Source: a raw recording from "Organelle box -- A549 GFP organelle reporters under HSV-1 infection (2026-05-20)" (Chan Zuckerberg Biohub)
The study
Live A549 human lung adenocarcinoma cells, each well carrying one of several GFP-tagged organelle markers, were left uninfected or infected with mCherry-tagged herpes simplex virus 1 (HSV-1) at MOI 3 and imaged by spinning-disk confocal every 3 h.

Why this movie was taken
It is an uninfected control field from well A5, one of 9 control fields with this marker; 16 fields of infected well B5 are the comparison. Nobody chose it for what it shows. Top left: GFP-tagged RPL36 (marker for ribosomes), a maximum projection that may not span the cells' whole depth. Top right: label-free phase, one plane, reconstructed from brightfield. Bottom left: the virus's mCherry channel, one plane; no virus was added here. Bottom right: Hoechst (DNA), one plane. Scale 0.349 µm per pixel. Eight frames, at 0 to 21 h after virus was added to the infected wells; cells can move, divide or detach unseen between frames. Fluorescence is reduced in size, with gamma 0.7 and fixed contrast; the brightest parts can saturate. Bleaching, drift and focus are uncorrected. Fields of one well may overlap and are not independent replicates.

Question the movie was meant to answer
Without virus, how do the ribosome marker, nuclei and cell layer look over 21 h, as a baseline for infected wells?

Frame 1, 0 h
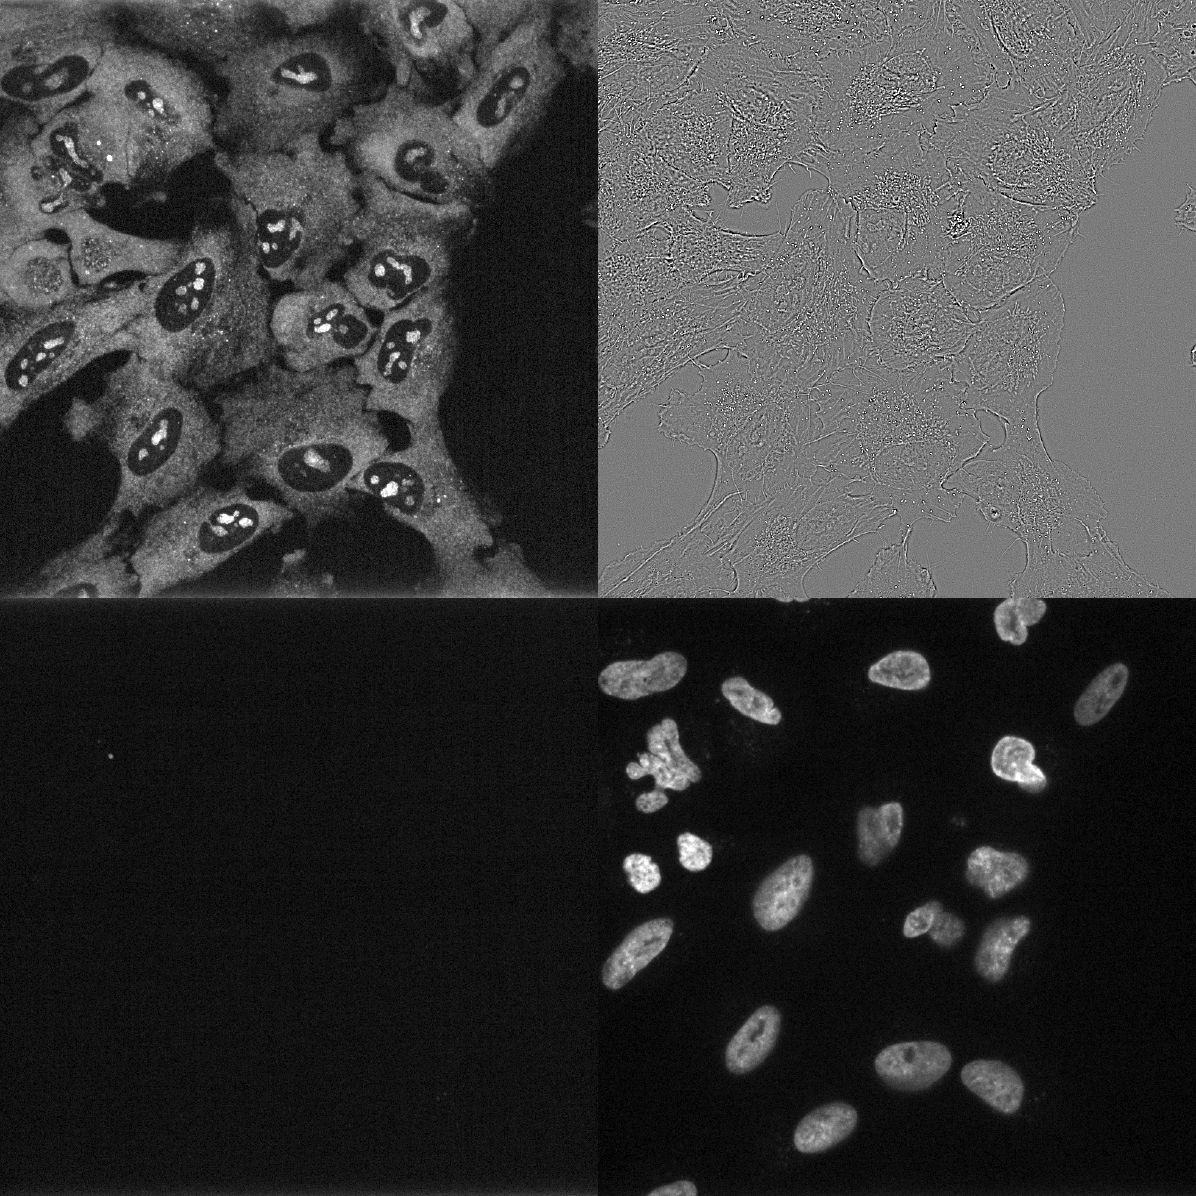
These A549 cells are running the ribosome assembly line that HSV-1 would later have to exploit. RPL36, a protein of the large subunit, is made in the cytoplasm, imported into the nucleus and built onto rRNA in nucleoli; finished subunits are then exported to translate mRNA. The tagged protein shows both ends of that route: bright, irregular nucleoli inside a dark nucleoplasm, and a diffuse cytoplasmic pool. The low nucleoplasmic signal suggests that subunits do not accumulate between assembly and export. In other work, HSV-1 remodels nucleoli and pushes chromatin to the nuclear edge while using host ribosomes, so this field sets the uninfected reference.

At 0 h the cells are spread and form a patchy sheet with open borders, leaving room to migrate and divide. Most nuclei are smooth ovals with nucleoli lying in Hoechst-poor gaps. Two small, compact, Hoechst-bright neighbours lack the dark nucleoplasm and large nucleoli, holding speckled RPL36 instead; they are probably sisters just out of mitosis, rebuilding nucleoli. Next to them lies a severely lobed nuclear mass with a separate fragment. It holds about twice the Hoechst signal of a typical neighbour and is split by a cleft, so it may be two nuclei pressed together rather than one misdivided nucleus; either way, odd nuclear outlines occur without virus. The brightest mCherry speck and a faint companion coincide with bright GFP-channel granules, so autofluorescence is likelier than virus.

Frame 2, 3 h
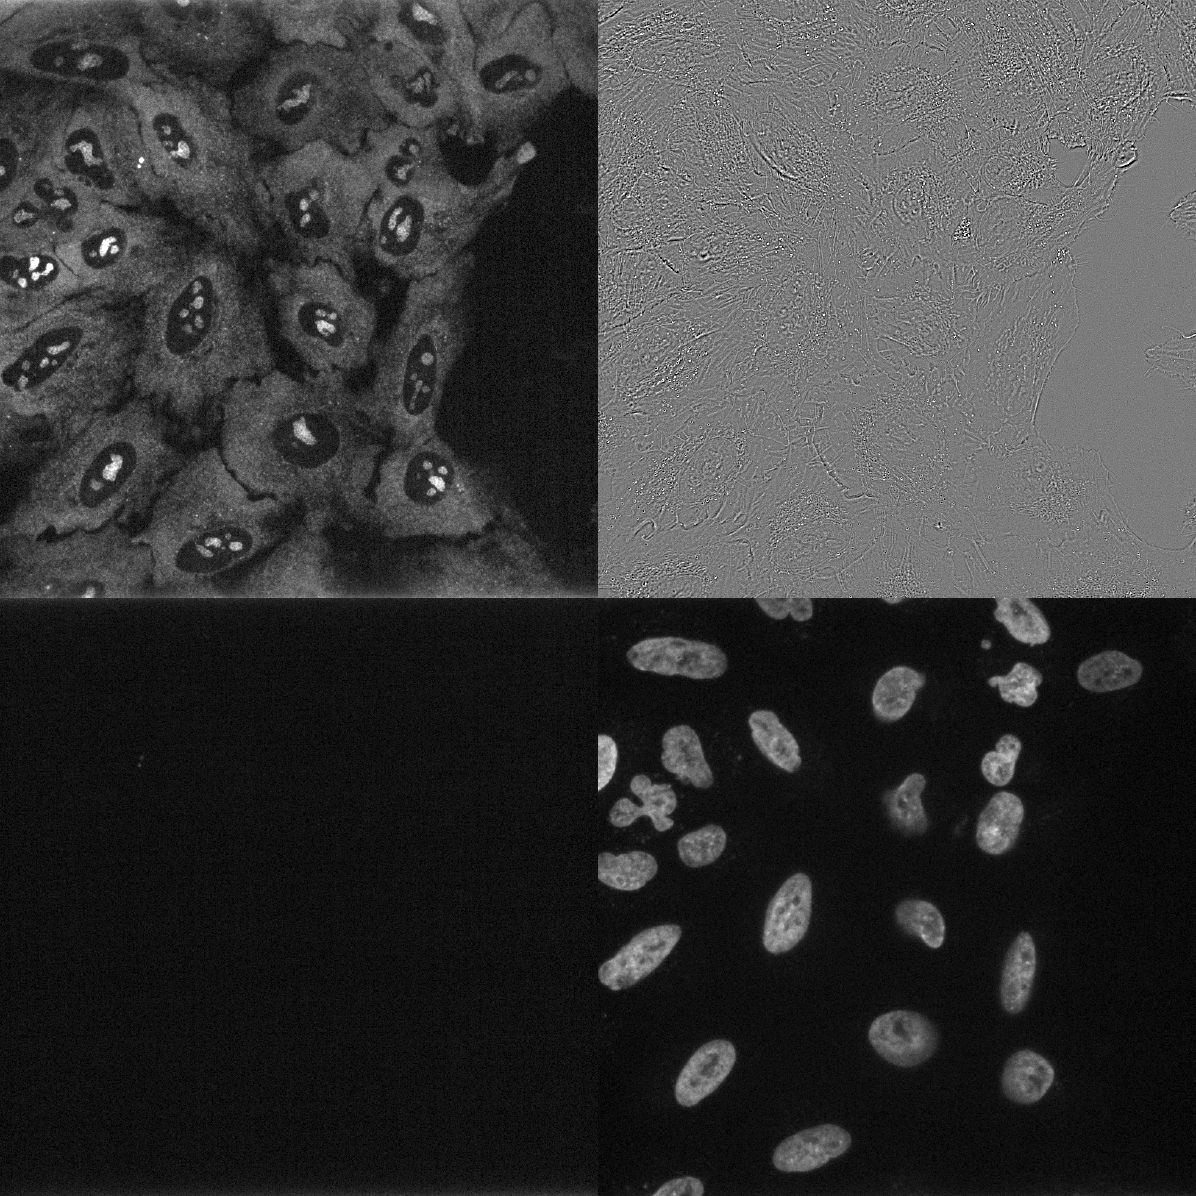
The two small daughter cells have restarted ribosome production. Where RPL36 was speckled through compact nuclei, each now has a dark nucleoplasm holding some of the brightest nucleoli in the field, and its chromatin has spread into a larger, dimmer Hoechst nucleus. This supports the recent-mitosis reading: as rRNA transcription resumes in early G1, nucleolar material probably gathers around active rDNA and draws in newly imported RPL36.

Another cell, near the large free border, has probably passed through a whole mitosis since 0 h. Its single Hoechst-bright nucleus is replaced by two smaller lobed nuclei about 27 µm apart, each with roughly half the DNA signal. Both already have nucleoli.

The sheet is also spreading. Phase shows lamellae covering most of the internal gaps, while the large free border persists. Cytoplasmic RPL36 is about a quarter dimmer, probably because cells are flatter, though bleaching could contribute; it need not mean ribosome loss. Nuclei have shifted and turned as cells crawl.

The lobed mass now reads as two nuclei, one oval and one clover-shaped. The clover's lobes keep nucleoli, so this shape is compatible with continued ribosome assembly. The paired mCherry specks still match GFP-channel granules, favouring autofluorescence over virus.

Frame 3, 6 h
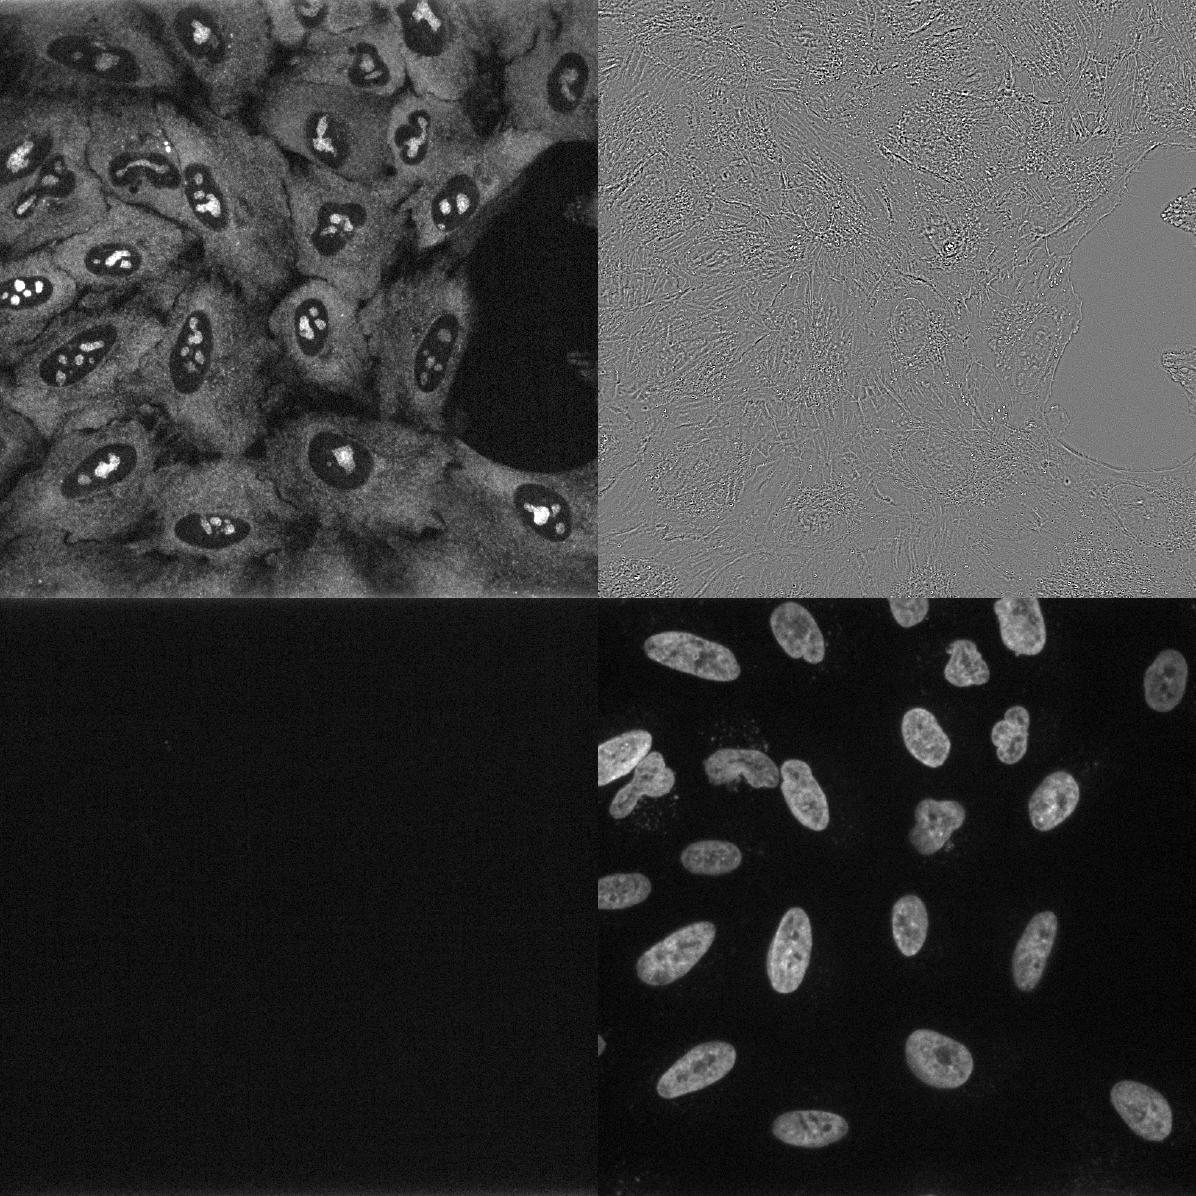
The sheet is closing its open space by spreading and crawling. Cells above and below the free area have advanced, the small internal gap has sealed, and a nucleus near the lower margin has moved toward and beneath the opening. The remaining border is a smooth concave arc, perhaps under actomyosin tension as seen in other epithelial gaps. I see no clear mitosis.

Nuclei are deforming as cells move. The severely lobed one is now longer with fewer distinct lobes, so a faulty division alone would not explain its changing outline; cytoskeletal forces or rotation could contribute. A neighbouring nucleus has bent into a kidney shape, its nucleolus an arched ribbon along the curve. RPL36 stays bright in nucleoli and low in nucleoplasm, so ribosome assembly appears maintained.

Faint Hoechst specks now surround some nuclei, perhaps mitochondrial DNA or dye-laden lysosomes, made clearer by focus. The fading mCherry speck still travels with the GFP-channel granules, again favouring autofluorescence.

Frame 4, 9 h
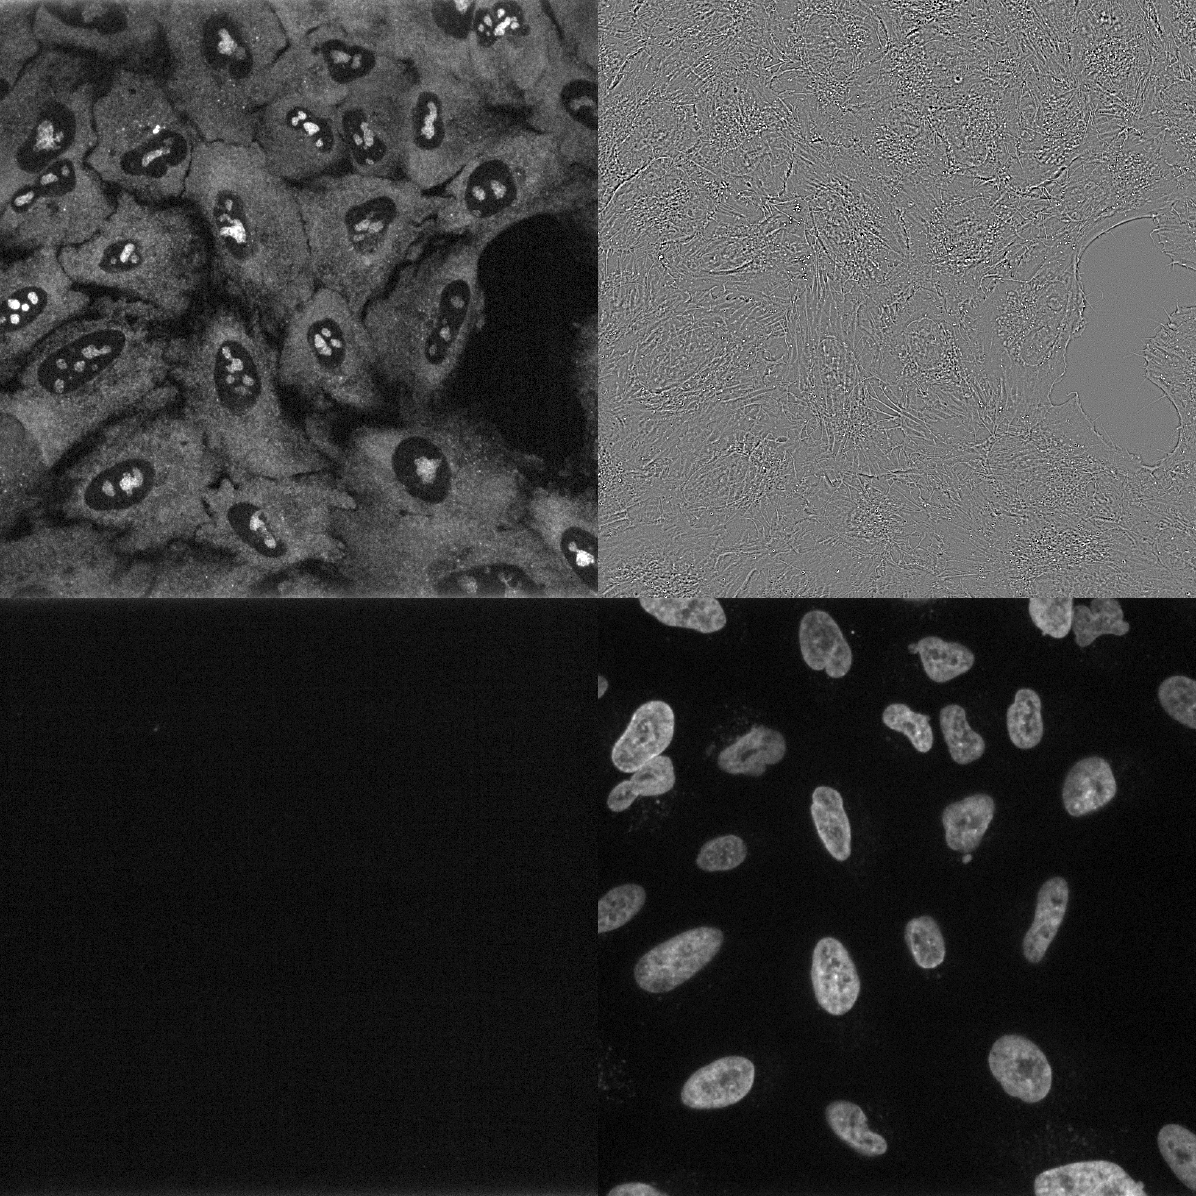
A cell in the upper part of the sheet has probably divided since 6 h. Its single large oval nucleus is gone, and two smaller, bent nuclei now lie side by side in its place. Both already have a dark nucleoplasm and RPL36-bright nucleoli, so ribosome assembly would have restarted within this interval, as in the first daughter pair. Mitosis itself fell between frames, and a neighbour crawling in could look similar.

The free space is closing from several sides. Phase shows the upper and left cells advancing while those opposite extend broad lamellae into it. The once-smooth arc is now indented, which favours local protrusion over a uniform actomyosin purse-string. The lamellae are dim for RPL36, probably because they are thin.

The kidney-shaped nucleus has become more compact, so its bend was partly reversible. A small Hoechst-positive body, faint beside another irregular nucleus at 6 h, is now distinct there. It is also brighter than the surrounding cytoplasm in the GFP channel, and a granular, faintly Hoechst-positive remnant lay between cells in this area at 0 and 3 h. It may therefore be engulfed debris or a dye-laden lysosome; a micronucleus holding nucleolar material is also possible. The virus-channel speck still sits with the GFP-channel granules.

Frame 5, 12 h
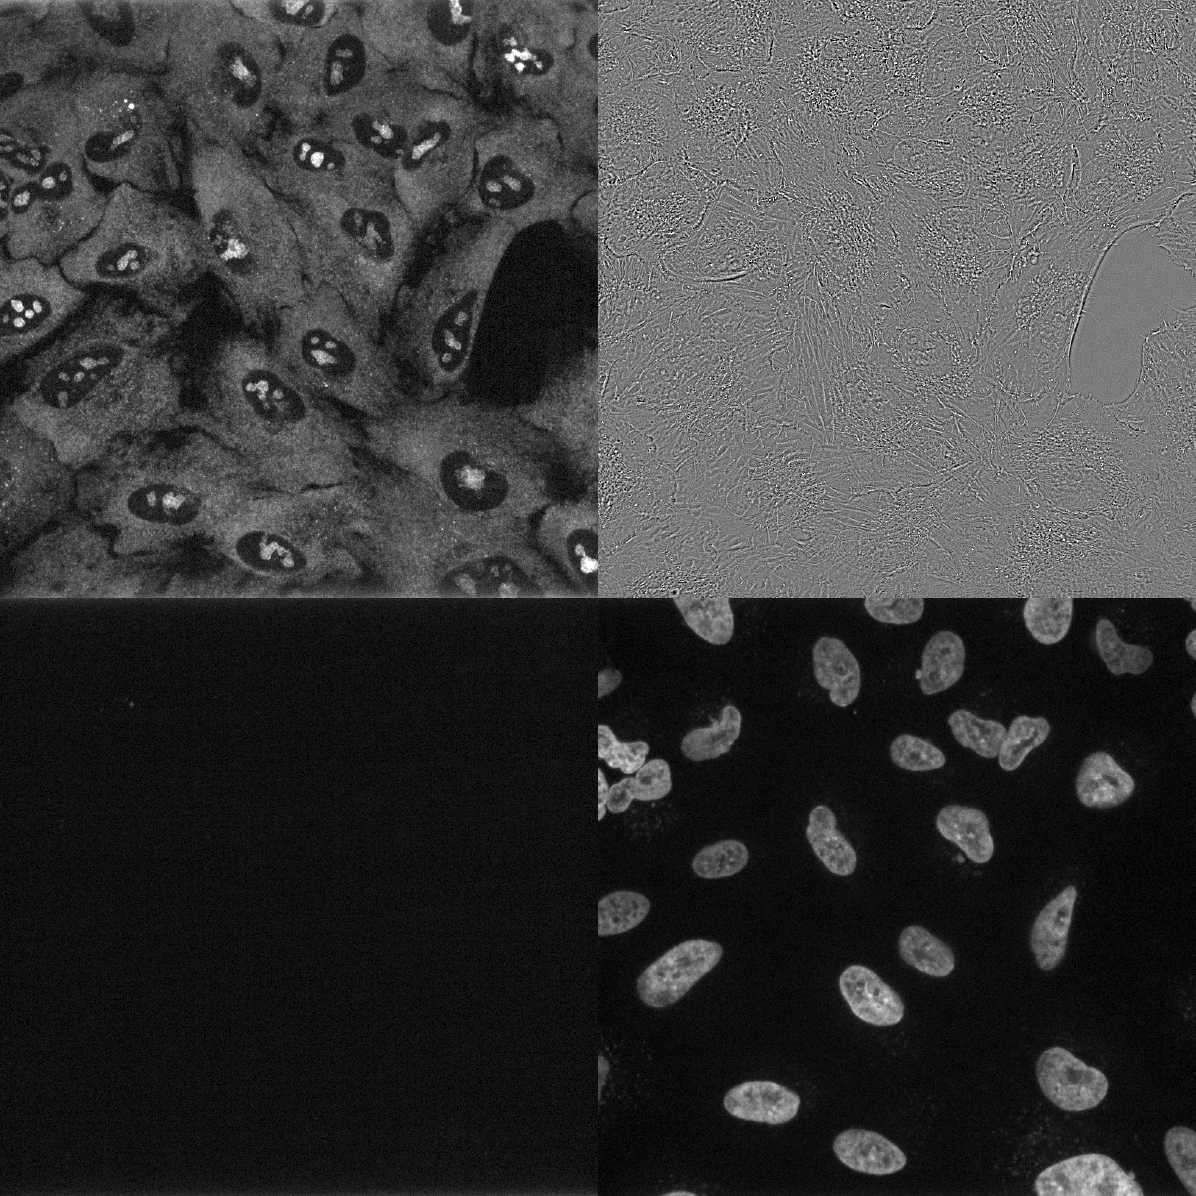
Another cell has probably divided, at the left edge of the sheet. Its large nucleus, the brightest there for Hoechst at 9 h, is replaced by a smaller, ragged, Hoechst-bright one with about half the DNA signal, and a second bright nucleus is partly visible at the field edge. RPL36 already marks thin, dim nucleoli in the visible one, fitting early G1, though the second nucleus could have moved in.

The cells are still closing the gap, but its sides now behave differently. The cells below have pushed lamellae upward, while the cell on the left has gained little ground and replaced its indented edge with a long, smooth border that phase shows sharply. Its nucleus has become a teardrop lying along that border, suggesting tension, perhaps from an actin cable. My 9 h preference for protrusion was too simple: both mechanisms may act at different edges.

Nuclear shape remains reversible. One probable daughter has changed from bent to oval, as has a nucleus in the lower sheet. The small Hoechst body stays beside its nucleus and still exceeds the cytoplasm in the GFP channel, which fits debris or a lysosome at least as well as a micronucleus.

Interphase nucleoplasm stays dark around RPL36-bright nucleoli, so these deformations occur without obvious loss of nucleolar organisation. The virus-channel speck again moves with its GFP-channel granule, supporting autofluorescence.

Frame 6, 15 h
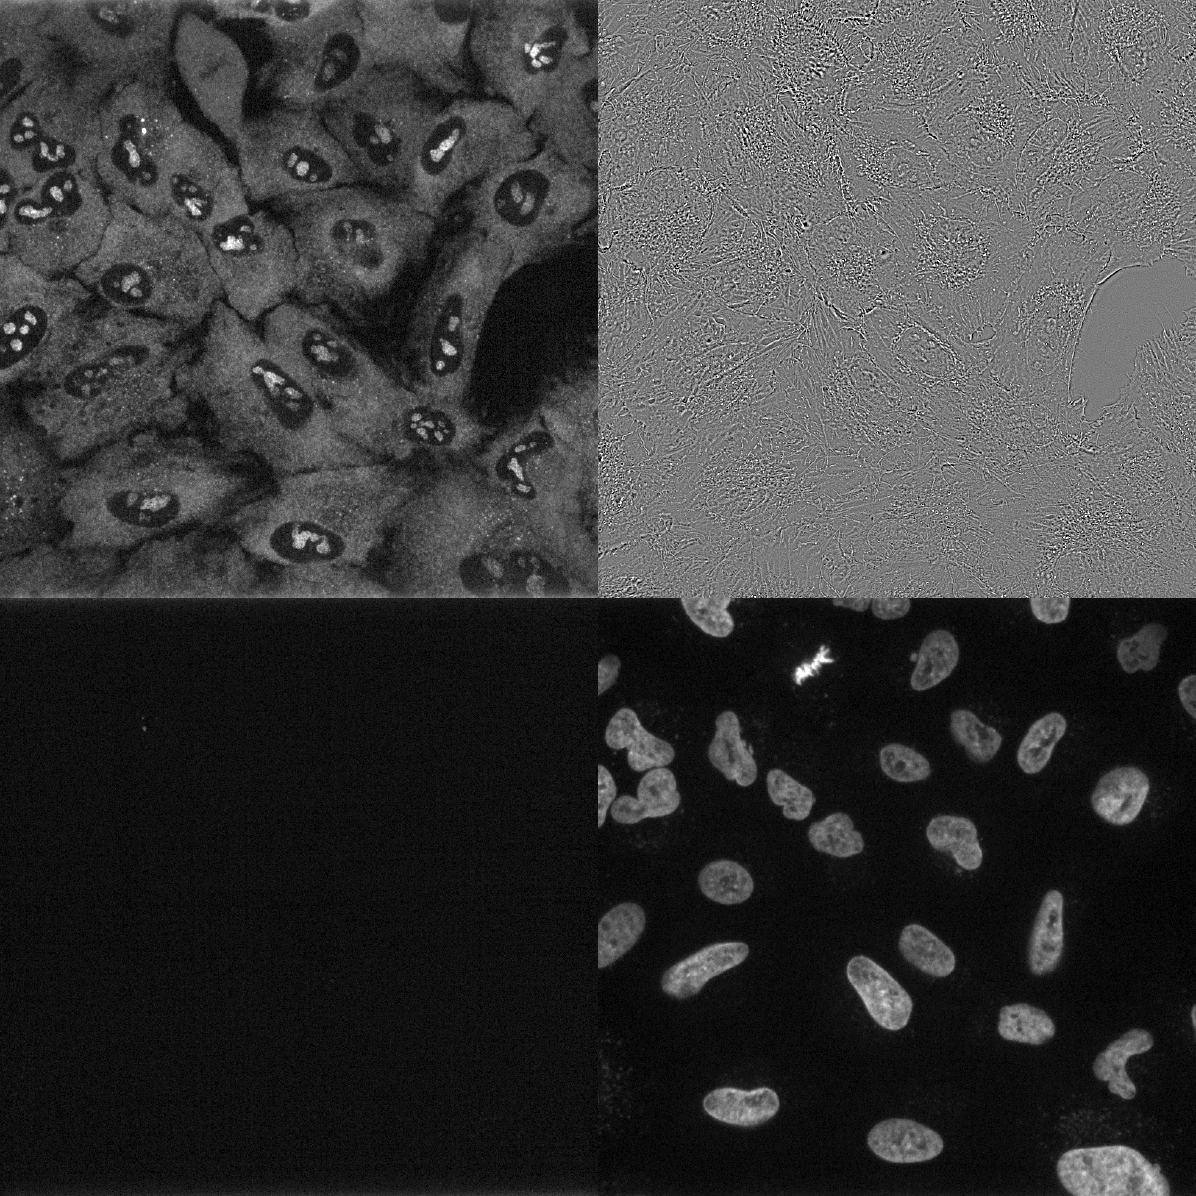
Cell division is now caught directly: an upper cell is in prometaphase or metaphase, its Hoechst signal condensed into a ragged, very bright plate with chromosome arms protruding. RPL36 fills this cell almost evenly, without nucleoli or a dark nucleus. The nuclear envelope has probably broken down, letting cytoplasmic ribosomes mix around the chromosomes; in other work, mitotic Cdk1 activity also shuts off rRNA transcription. The cell has narrowed and partly retracted from its neighbours rather than become a sphere.

Two more divisions probably began and finished since 12 h. In the upper-left sheet and below the gap, pairs of smaller nuclei occupy areas that each held one larger nucleus. All four already contain RPL36-bright nucleoli, so assembly would have resumed quickly, though migration could mimic division. The strongly curved nucleus in the lower pair shows that such shapes arise without virus.

The gap shrinks slowly from its upper and right edges. Its left border holds, and the nucleus there has elongated further along it, consistent with tension.

